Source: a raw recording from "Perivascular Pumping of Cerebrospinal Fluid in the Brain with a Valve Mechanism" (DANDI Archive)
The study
The authors image penetrating branches of the middle cerebral artery in the cortex of living mice, at two depths (0 and 100 µm), and puff air on the whiskers to study functional hyperemia, the blood-flow response to neural activity. They ask how arterial wall motion could pump cerebrospinal fluid along the spaces around these vessels.

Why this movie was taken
It is one of many recordings across mice and depths, not chosen for what it shows. The mouse is a male C57BL/6JRj, 104 days old. FITC dye in the blood (excited at 910 nm) makes vessel lumens bright; the wall and the fluid around it are not labelled. One grayscale panel: the round profile near the centre is the artery in cross-section, with other vessels around it. Depth is 100 µm by session name, though the file's stock description says 0 µm. Baseline 0 to 30 s, air puffs 30 to 60 s, no stimulus 60 to 91 s (protocol timing). Each of 180 frames averages 30 raw frames (about 0.5 s), so heartbeat pulsation is not resolved. Single plane, fixed contrast, enlarged 3x; motion and bleaching not corrected; no scale recorded.

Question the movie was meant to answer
Does the width or brightness of the artery's lumen, or of the other vessels, change across baseline, whisker stimulation and afterwards, and if so when and how?

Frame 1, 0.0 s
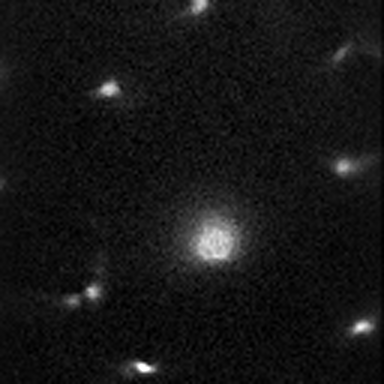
A penetrating arteriole is carrying blood from the cortical surface down to the capillary bed, and we are looking along its axis. FITC in the plasma fills its lumen, the largest round profile here. Red cells exclude the dye, but many pass during each half-second average, so none is resolved. The small profiles around it are probably mostly capillaries crossing the plane, some cut across and others running obliquely. None lies close to the arteriole, consistent with the capillary-poor sleeve known around cortical arterioles, where oxygen diffuses directly from the artery.

The unlabelled wall holds a ring of smooth muscle under partial contraction. In other work, active neurons, interneurons and endothelium relax this muscle within a second or two of whisker stimulation, and because resistance falls steeply with radius, a small dilation delivers much more blood. The wall would then push outward on the surrounding fluid space, the possible pump this study asks about.

Now the animal is in baseline, before any puff. The lumen is open and filled, with a soft halo that is probably out-of-focus dye from the column above and below, so it should not be read as wall or leakage. One frame cannot show how much tone the muscle holds; this width is the reference for later.

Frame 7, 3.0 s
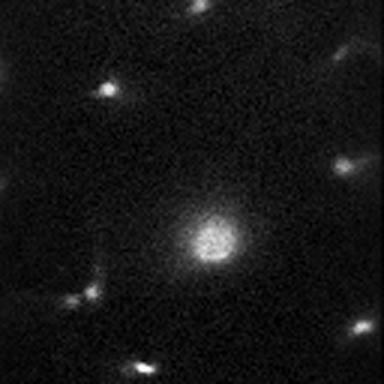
The arteriole has probably relaxed very slightly, although no puff has been given. Its lumen is about 5% wider at 2.5 and 3.0 s than over the first two seconds, while neighbouring frames normally differ by about 2%. The extra width lies mostly toward the broad halo and toward the nearby capillary that shows as two spots. The dye in the core is no more than slightly brighter, so this is mainly width. It could be the start of a slow spontaneous swing in muscle tone, which resting cortical arterioles show at around 0.1 Hz in other work (PMC12096159), or a slight axial tissue shift that samples a different level of the vessel. Two frames are too few to tell; a swing in tone should last several seconds and then reverse.

The capillaries stay in place, so there is little sideways brain movement. Some, such as the thin oblique one, flicker in brightness, probably from uneven red-cell passage or small focus shifts. The resting reference should therefore be a range of widths across the baseline, not the first frame alone.

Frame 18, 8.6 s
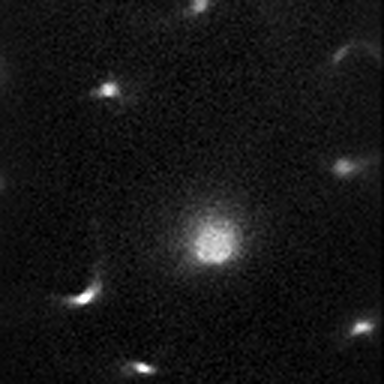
One capillary near the arteriole has probably just cleared a cell that was lodged in it. From 3.0 to 8.1 s, as since the start, it appeared as two bright spots with a fixed dark gap between them. At 8.6 s, within one half-second frame, dye fills the gap and joins the spots into one curved segment that is brightest where it had been dark. So these are probably not two vessels but one capillary, interrupted by something that excluded plasma.

Moving red cells would blur out in the half-second average, so a gap held for over eight seconds suggests a stationary cell. Most capillary stalls caught by fast imaging last less than eight seconds (PMC10495839), so such a plug is plausible. A leukocyte is my guess, since these are stiff and known to stall in cortical capillaries, but a stuck red cell is possible. A small axial shift bringing the bend into focus could also join the spots, but the other capillaries show no matching step, which favours the plug. Later frames must show whether the gap stays filled.

The arteriole meanwhile stays about 5% wider than in its first second, through roughly 7.6 s, and is only beginning to narrow at 8.6 s. That is long enough to suggest a small spontaneous relaxation, but nothing shows that it dislodged the cell.

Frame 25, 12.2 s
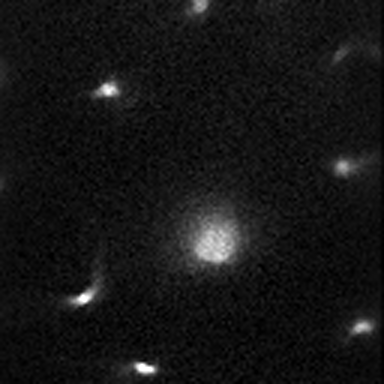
The arteriole is regaining the little tone it had lost. Its lumen narrows by about 5% between 8.6 and 12.2 s, back to its width in the first seconds, with no change in the dye inside. A widening that lasted from about 2.5 to 9 s and then reversed fits a small spontaneous swing in smooth muscle tone, though one swing cannot show a rhythm and a slow axial shift could mimic it.

The capillary nearby keeps plasma through its former gap. In every frame from 8.6 to 12.2 s the bend stays filled and brightest where it had been dark, while the limb beyond it is fainter and varies slightly. This fits a lodged cell that left and has not been replaced, although filling shows only that dye is present, not that blood is flowing fast. The filling came in a single half-second step and the arteriole narrowed gradually, so one shift in focus does not easily explain both.

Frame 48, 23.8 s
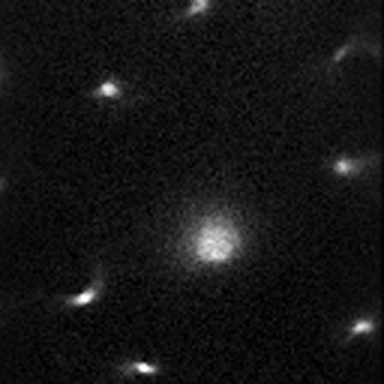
The arteriole gains a little more tone and then settles through a further 11.6 s of baseline. Its lumen narrows by about 4%, mostly before 18 s, and then stays level to within the flicker of neighbouring frames, about 2%. The dye in the core is unchanged. The smooth muscle is therefore probably completing the recovery from its early relaxation and reaching a steady balance of constricting and relaxing influences. No second swing follows, although the interval is long enough for about one cycle at 0.1 Hz, so any regular vasomotion is small here.

The formerly interrupted capillary stays filled, now for about 15 s, so nothing has visibly lodged there again. Meanwhile the thin oblique capillary shows more of its arch and the vessel at the field's edge looks longer at several times, including 23.8 s. That probably reflects slight axial movement; because the bend stays filled through it, the cleared-plug reading gains some support, without being proven.

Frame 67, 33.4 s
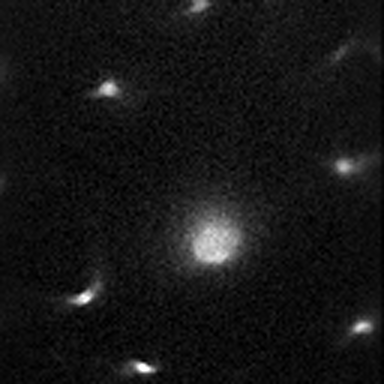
The arteriole is dilating about three seconds after the whisker puffs begin. Its lumen stays at resting width through 31.4 s and is at most a few percent wider at 31.9 and 32.4 s. It is about 5% wider at 32.9 s and about 15% wider at 33.4 s than late in the baseline, while the dye inside is no brighter. So the lumen has widened rather than its dye brightened, as expected if the smooth muscle ring is relaxing and blood pressure is pushing the wall outward. The edge moves outward all round, most toward the broad halo and toward the formerly interrupted capillary. A delay of two to three seconds is compatible with functional hyperemia; in other work, arterioles peak within about five seconds of whisker puffs and muscle calcium is lowest near 2.5 s (PMC9780254).

The capillaries do not widen visibly, and the formerly interrupted one stays filled. They also hold their positions, which argues against sideways movement. The thin oblique capillary looks fainter, but it flickers throughout, so it says little about focus. A real response should persist or grow.

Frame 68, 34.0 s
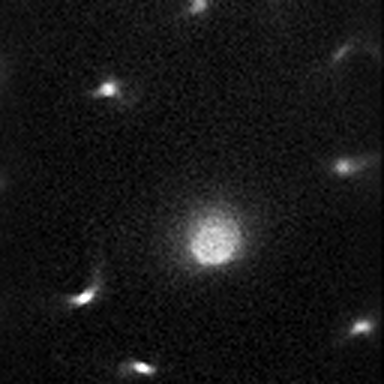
The arteriole is still dilating quickly, so its smooth muscle is continuing to relax about 4 s after the puffs began. Its lumen gains about another 8% in this half second and is now more than a fifth wider than late in the baseline. That step is about four times the usual difference between neighbouring frames. The edge moves outward on every side, further toward the broad halo and the flanks and least on the opposite side, so the ring is opening as a whole. The unevenness may mean that the vessel runs slightly tilted through the plane, or that its wall is more constrained on one side.

The thin oblique capillary, fainter at 33.4 s, has sharpened again while the arteriole kept widening, so a focus shift explains the widening poorly. The other capillaries keep their widths and positions. If the dilation extends along the vessel, a fifth more width would cut its resistance to about half, and its wall would be pressing into the surrounding fluid space, which is unlabelled here.

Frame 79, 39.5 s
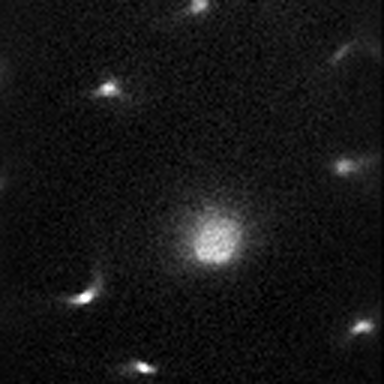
The arteriole reaches its widest and then slowly regains tone while the puffs continue. Its lumen grows a little further to a peak at about 34.5 to 35.5 s, roughly 25 to 30% wider than late in the baseline. It then narrows gradually, and by 39.5 s it is still about 15% wider. The dilation therefore rose within about two seconds and is fading much more slowly. The edge draws in on every side, most on the side facing the formerly interrupted capillary, where it leaves dim halo.

Smooth muscle is probably contracting again as the whisker response adapts. In other work on awake mice, arterioles also peak within five seconds, but they then widen progressively while 30 s puffs continue (PMC9780254), so this early decline is not the only known pattern. A spontaneous swing that happened to coincide is another possibility. Axial movement along a tilted vessel is unlikely to be the main cause, because the whole outline expanded and shrank while the other capillaries kept their positions and widths. The former gap stays filled.

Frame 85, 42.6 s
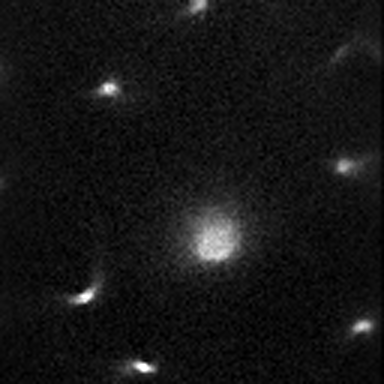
The arteriole keeps regaining tone while the puffs continue, so the early dilation is not being held. Its lumen loses about another 10% of resting width between 39.5 and 42.6 s, and ends about 5% wider than just before the puffs, a width it also had early in the baseline. The edge retreats on all sides, including the one opposite the broad halo, and the once-filled margin fades to dim haze. The core keeps its brightness, so reduced dye does not explain the narrowing.

Renewed smooth muscle contraction, as the whisker response adapts or a spontaneous swing reverses, would do this. The muscle has now taken about seven seconds to undo what it did in two, as expected if relaxation was driven by a brief burst of signals and tone recovers slowly. The vessel is near its resting range, and there is no undershoot. The thin oblique capillary shows more or less of its arch from frame to frame without the lumen following it. The other capillaries keep their positions and widths, and the former gap stays filled.

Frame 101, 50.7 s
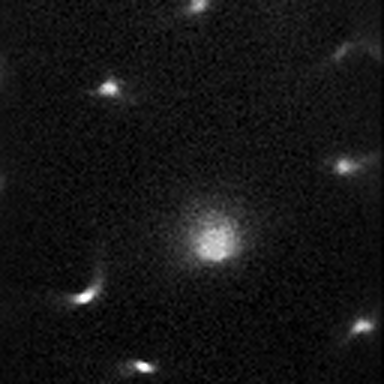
The arteriole finishes returning to its pre-puff tone although puffs are still scheduled for another nine seconds or so. Its lumen narrows slowly by about another 7% from 42.6 to 50.7 s, with the dye in the core unchanged, and ends at the width it had just before stimulation. The smooth muscle has therefore given up its early relaxation completely, with no second dilation and no clear undershoot so far.

Eight seconds should have covered most of a cycle at 0.1 Hz, so a regular oscillation is not evident. The course fits a brief early response that adapted, either because neurons respond less to repeated puffs or because constricting signals now offset the dilating ones; this movie cannot separate these.

The formerly interrupted capillary stays filled, and its fainter limb varies only slightly. The other capillaries keep their widths and positions.

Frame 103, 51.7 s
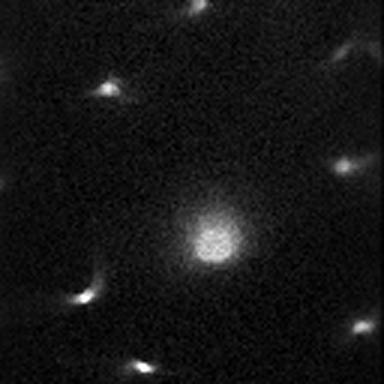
The arteriole is probably beginning to dilate a second time while puffs are still being delivered. Its lumen is only a few percent wider at 51.2 s than at 50.7 s, within flicker, but about 15% wider at 51.7 s. The core is no brighter, so the lumen has widened rather than its plasma signal risen. This matches the size of the first widening at 33.4 s.

Renewed relaxation of the smooth muscle would do this, driven by the continuing puffs, a change in the animal's arousal or a spontaneous swing in tone. The thin oblique capillary dims at 51.2 s and looks more blurred at 51.7 s, so a slight axial shift could contribute, but the other capillaries barely change as yet. If muscle is relaxing, the lumen should stay wide or keep growing over the next few seconds.

The formerly interrupted capillary remains filled, and the others keep their positions without clear widening.

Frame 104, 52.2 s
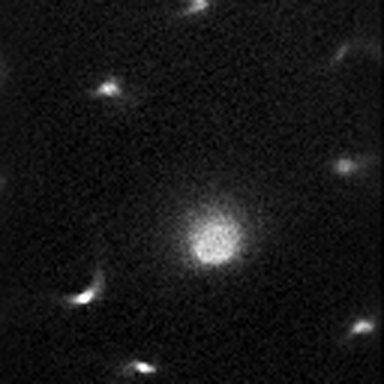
The arteriole keeps dilating, about 22 s into the puffs. Its lumen gains roughly another 10% in half a second and is now about a quarter wider than late in the baseline. The edge moves outward on every side, furthest toward the broad halo and the flanks and least opposite the halo, and the core is at most slightly brighter. The first dilation rose just as fast and with the same unevenness, so the same mechanism probably acts again: relaxation of the smooth muscle ring. What triggers it now is unclear; continuing puffs, a change in the animal's arousal or a spontaneous swing in tone are all possible.

The tissue may also have moved in depth, because the thin oblique capillary looks narrower and a capillary on that same side of the field has suddenly dimmed by about a fifth. If that shift caused the widening, the lumen should stay wide for as long as that capillary stays dim. If muscle caused it, the two should part. The formerly interrupted capillary stays filled.

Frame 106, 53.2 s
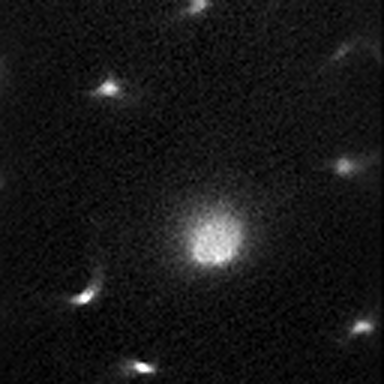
The arteriole reaches the height of its second dilation, about as wide as at its first peak. Its lumen grows a little further between 52.2 and 53.2 s, to between 25 and 30% wider than late in the baseline, and the rise is levelling off. The core is slightly brighter, perhaps because a wider lumen fills more of the focal volume, but the outline has moved outward on every side, so this is a change in width. About two seconds from onset to peak matches the first dilation and suits smooth muscle relaxation.

The thin oblique capillary shows more of its arch at 52.7 s and blurs again at 53.2 s while the arteriole stays wide, which counts against a focus shift as the whole cause. The capillary that dimmed at 52.2 s is still dim, so the tissue may have settled at a slightly different depth, or that capillary may carry less plasma. The formerly interrupted capillary keeps plasma through its bend, and no capillary clearly widens.

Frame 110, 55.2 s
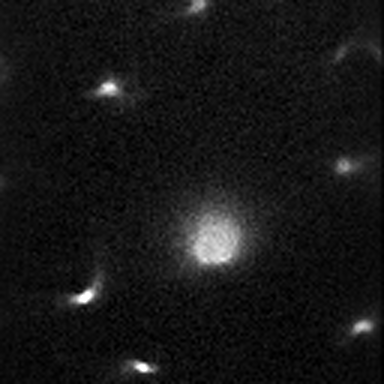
The arteriole holds most of its second dilation while the puffs continue. Its lumen narrows by only two or three percent between 53.2 and 55.2 s, and is still about a quarter wider than late in the baseline. The core has dimmed slightly from its maximum. The smooth muscle therefore remains relaxed, perhaps just starting to regain tone, as it did at the same stage of the first dilation.

By 55.2 s the thin oblique capillary shows its arch on both sides again, yet the arteriole stays wide, so focus on that capillary and width of the lumen do not go together. The capillary that dimmed at 52.2 s remains dim, so a lasting depth shift is still possible and may add to the apparent width. Another capillary, further from the arteriole, brightens for a second or so, without its neighbours, probably from a change in the cells passing through it.

The formerly interrupted capillary stays filled, and the others do not widen.

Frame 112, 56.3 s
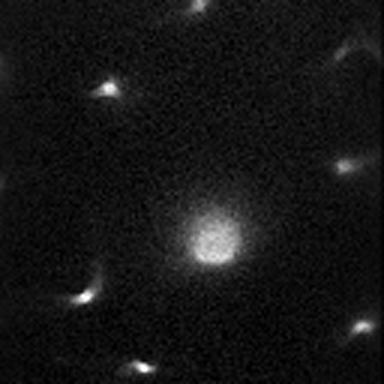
The arteriole stays widely dilated, with no clear change in this second. From 55.2 to 56.3 s its lumen keeps the same width to within flicker, still nearly a quarter wider than late in the baseline and close to its first peak. The core dims by about 5%, back to its level before this dilation, while the width holds, so the two do not simply follow one another. Four seconds after its onset, the smooth muscle is still relaxed and has regained little tone.

The thin oblique capillary shows its arch, though more faintly at 56.3 s, and the capillary that dimmed at 52.2 s is still dim. Small depth shifts therefore continue without a matching change in the arteriole. The formerly interrupted capillary stays filled through its bend, and the other capillaries keep their positions without clear widening.

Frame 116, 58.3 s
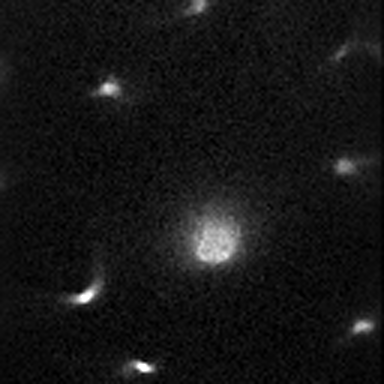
The arteriole is regaining tone in the last seconds of the puffs. Its lumen loses nearly a tenth of resting width from 56.3 to 58.3 s and is then about 15% wider than late in the baseline. The edge draws in on all sides, most toward the broad halo, the flanks and the formerly interrupted capillary, leaving dim haze where the margin had been filled. The core loses only a few percent, so falling dye is an unlikely cause. Renewed smooth muscle contraction explains this, and the pace resembles the decline after the first dilation. The vessel is therefore giving up its second dilation before stimulation ends.

The capillary that dimmed at 52.2 s has not recovered, although the lumen is narrowing. If a depth shift had widened the arteriole, both should have returned together, so axial movement is a smaller part of the explanation than muscle. The formerly interrupted capillary shows more of its fainter limb at 57.3 and 58.3 s and stays filled, and the other capillaries do not clearly widen.

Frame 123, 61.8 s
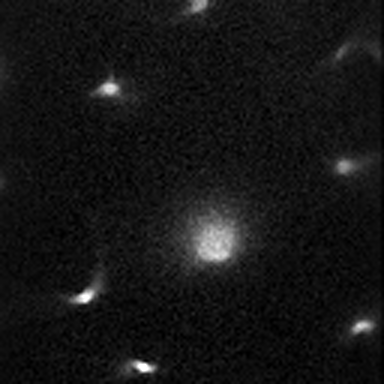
The arteriole finishes losing its second dilation as the puffs end, at about 60 s. Its lumen narrows steadily from about 15% above its late-baseline width at 58.3 s to about 10% at 59.8 s and within a few percent at 61.8 s. The decline began before the puffs stopped and runs through 60 s with no clear break. So the smooth muscle is probably completing a recovery already under way, rather than responding to the end of the stimulus, although withdrawal of the last dilating signals may contribute.

There is no undershoot yet, though less than two seconds have passed. The core keeps its brightness to within a few percent, so the narrowing is a change in width. The thin oblique capillary shows its arch in most of these frames, and the capillary that dimmed at 52.2 s stays dim, so the lumen has returned to rest while that change has not. That is what muscle would do and a shared depth shift would not. The formerly interrupted capillary stays filled, and the others do not widen.

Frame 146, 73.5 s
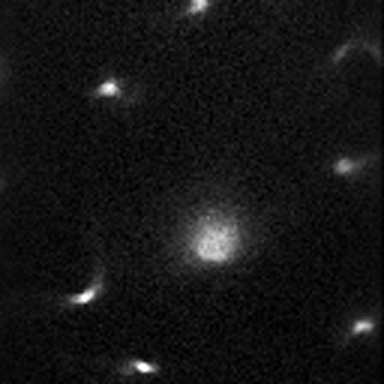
The arteriole holds its resting tone for about 13 s after the puffs end, with no clear delayed undershoot. Its lumen narrows a last few percent by about 64 s and then stays within a few percent of its late-baseline width to 73.5 s. The smooth muscle is therefore probably balanced again. The core is about 5% dimmer than in the baseline, which may be slow bleaching, dye loss or drift, and does not alter the width.

The formerly interrupted capillary shows a brief disturbance. From about 62.3 to 63.3 s the bend brightens toward the arteriole while the limb on its other side cuts off sharply and falls to about half its signal, and by 63.9 s both have recovered. No other capillary does this, so a cell probably paused in that limb or crept through it, displacing plasma for a second or so. That it happens in the same capillary as the early gap suggests a narrow or awkward passage there, but two events do not prove it. The bend itself stays filled throughout.

The thin oblique capillary shows its arch in most frames, so depth varies only slightly. The other capillaries do not widen.

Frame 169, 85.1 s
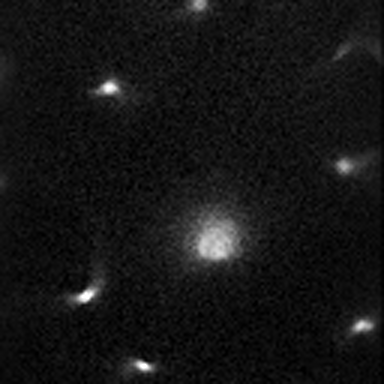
The arteriole keeps its resting tone, give or take a few percent, through another 11.6 s without stimulation. Its lumen is about 5% wider than late in the baseline near 74.5 s, three to four percent narrower at 80 to 82 s, and back at that width by 85.1 s. These are small, slow changes like the one early in the baseline, and much smaller than the dilations during the puffs. They may be weak spontaneous swings in smooth muscle tone. The core is briefly dimmer at 74 to 75.5 s, however, and at 80 to 82 s the lumen is displaced slightly away from its usual lower edge toward the halo, so tissue movement probably contributes. About 25 s after the puffs there is no large late constriction or rebound dilation.

The thin oblique capillary still shows its arch, slightly less at 85.1 s, and the vessel at the field's edge varies in length from frame to frame without the arteriole following. The formerly interrupted capillary stays filled, with no further interruption.

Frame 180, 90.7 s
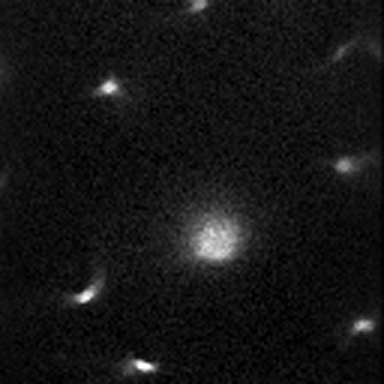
The arteriole ends the recording close to its resting tone, about 30 s after the puffs stopped. Its lumen keeps the same width to within flicker from 85.1 to 90.2 s. At 90.7 s it is about 4% wider, with no brighter core, but this is one frame. It may be the start of another small relaxation of the smooth muscle or a slight depth shift; the movie stops too soon to tell.

Over the whole movie, the best-supported events are two dilations during the puffs, at about 33 and 52 s. Each rose in about two seconds to a quarter or more above resting width, moved the edge outward all round, and took seven to ten seconds to fade. The second is as large as the first and faded while a neighbouring capillary stayed dim, so it was probably mostly a change in muscle tone, whatever triggered it. The capillaries never clearly widened, and the one that filled at 8.6 s stayed filled, apart from a brief interruption of one limb near 63 s.

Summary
A penetrating arteriole carries blood down from the cortical surface, and the tone of its smooth muscle sets how much reaches the capillaries. FITC plasma outlines the lumen. At rest its calibre made one small swing, about 5% wider from 2.5 to 9 s, then settled by about 18 s. The lumen began to widen about 3 s after the puffs began and peaked at 34.5 to 35.5 s, 25 to 30% above its late-baseline width, probably because the muscle relaxed. It then narrowed slowly, though the puffs continued, and was back at its pre-puff width by about 50 s. A second dilation of the same size began at 51.7 s, peaked near 53 s, held to about 56 s and was gone by about 62 s. Afterwards the vessel stayed within about 5% of rest. The capillaries never clearly widened. One near the arteriole, interrupted by a dark gap through 8.1 s, filled by 8.6 s and stayed filled, apart from a brief interruption of one limb at about 62.3 to 63.3 s.

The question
Yes, for the artery. Its lumen widened twice during stimulation, by a quarter or more each time, against a baseline that varied by a few percent. Core brightness changed by less than a tenth, so these are changes in width, not dye. The first fits functional hyperemia in timing. The second began about 22 s into the puffs and its trigger is not recorded. The edge moved outward all round both times. At 52.2 s a neighbouring capillary dimmed by about a fifth and stayed dim for over 20 s, but the lumen returned within ten, so depth movement can be only part of the explanation. The second decline began before the puffs stopped, and nothing clear followed their end. Other vessels flickered without clear widening; the largest lasting brightness change, the filling at 8.6 s, preceded stimulation. This is one trial, so it cannot by itself tie either dilation to the puffs.

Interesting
1. The arteriole dilated twice during one 30 s stimulus. In another recording of the same field it did so again, by about 20% near 35 s and 33% near 53 s, and an arteriole in another mouse widened by nearly 20% near 34 and 48 s. But the repeat recording also showed a 10% dilation near 86 s with no puff, so arousal or movement could be the trigger. In other work on awake mice the response to 30 s of puffs has early and late components, the late one amplified by astrocytes, though that dilation builds without returning to baseline first (PMC9780254). I am confident of the two dilations, less so of the cause. Sham puffs, whisker and pupil tracking and astrocyte calcium imaging would separate these.

2. The capillary gap may have been a stalled leukocyte or red cell that left before any puff. I am moderately confident, since filling came in one half-second step and lasted over 80 s, and the repeat recording shows the same vessel as one continuous curved segment. The brief interruption near 63 s suggests that cells may catch there repeatedly. Labelled leukocytes and line scans of red-cell flow would test it.

3. The arteriole widened all round but unevenly: its edge moved outward by about a third of the radius toward the broad halo and about a fifth on the opposite side. The vessel may be tilted, or its wall may be more constrained on one side, which would displace perivascular fluid asymmetrically. Stacks with labelled wall and perivascular fluid would separate these.

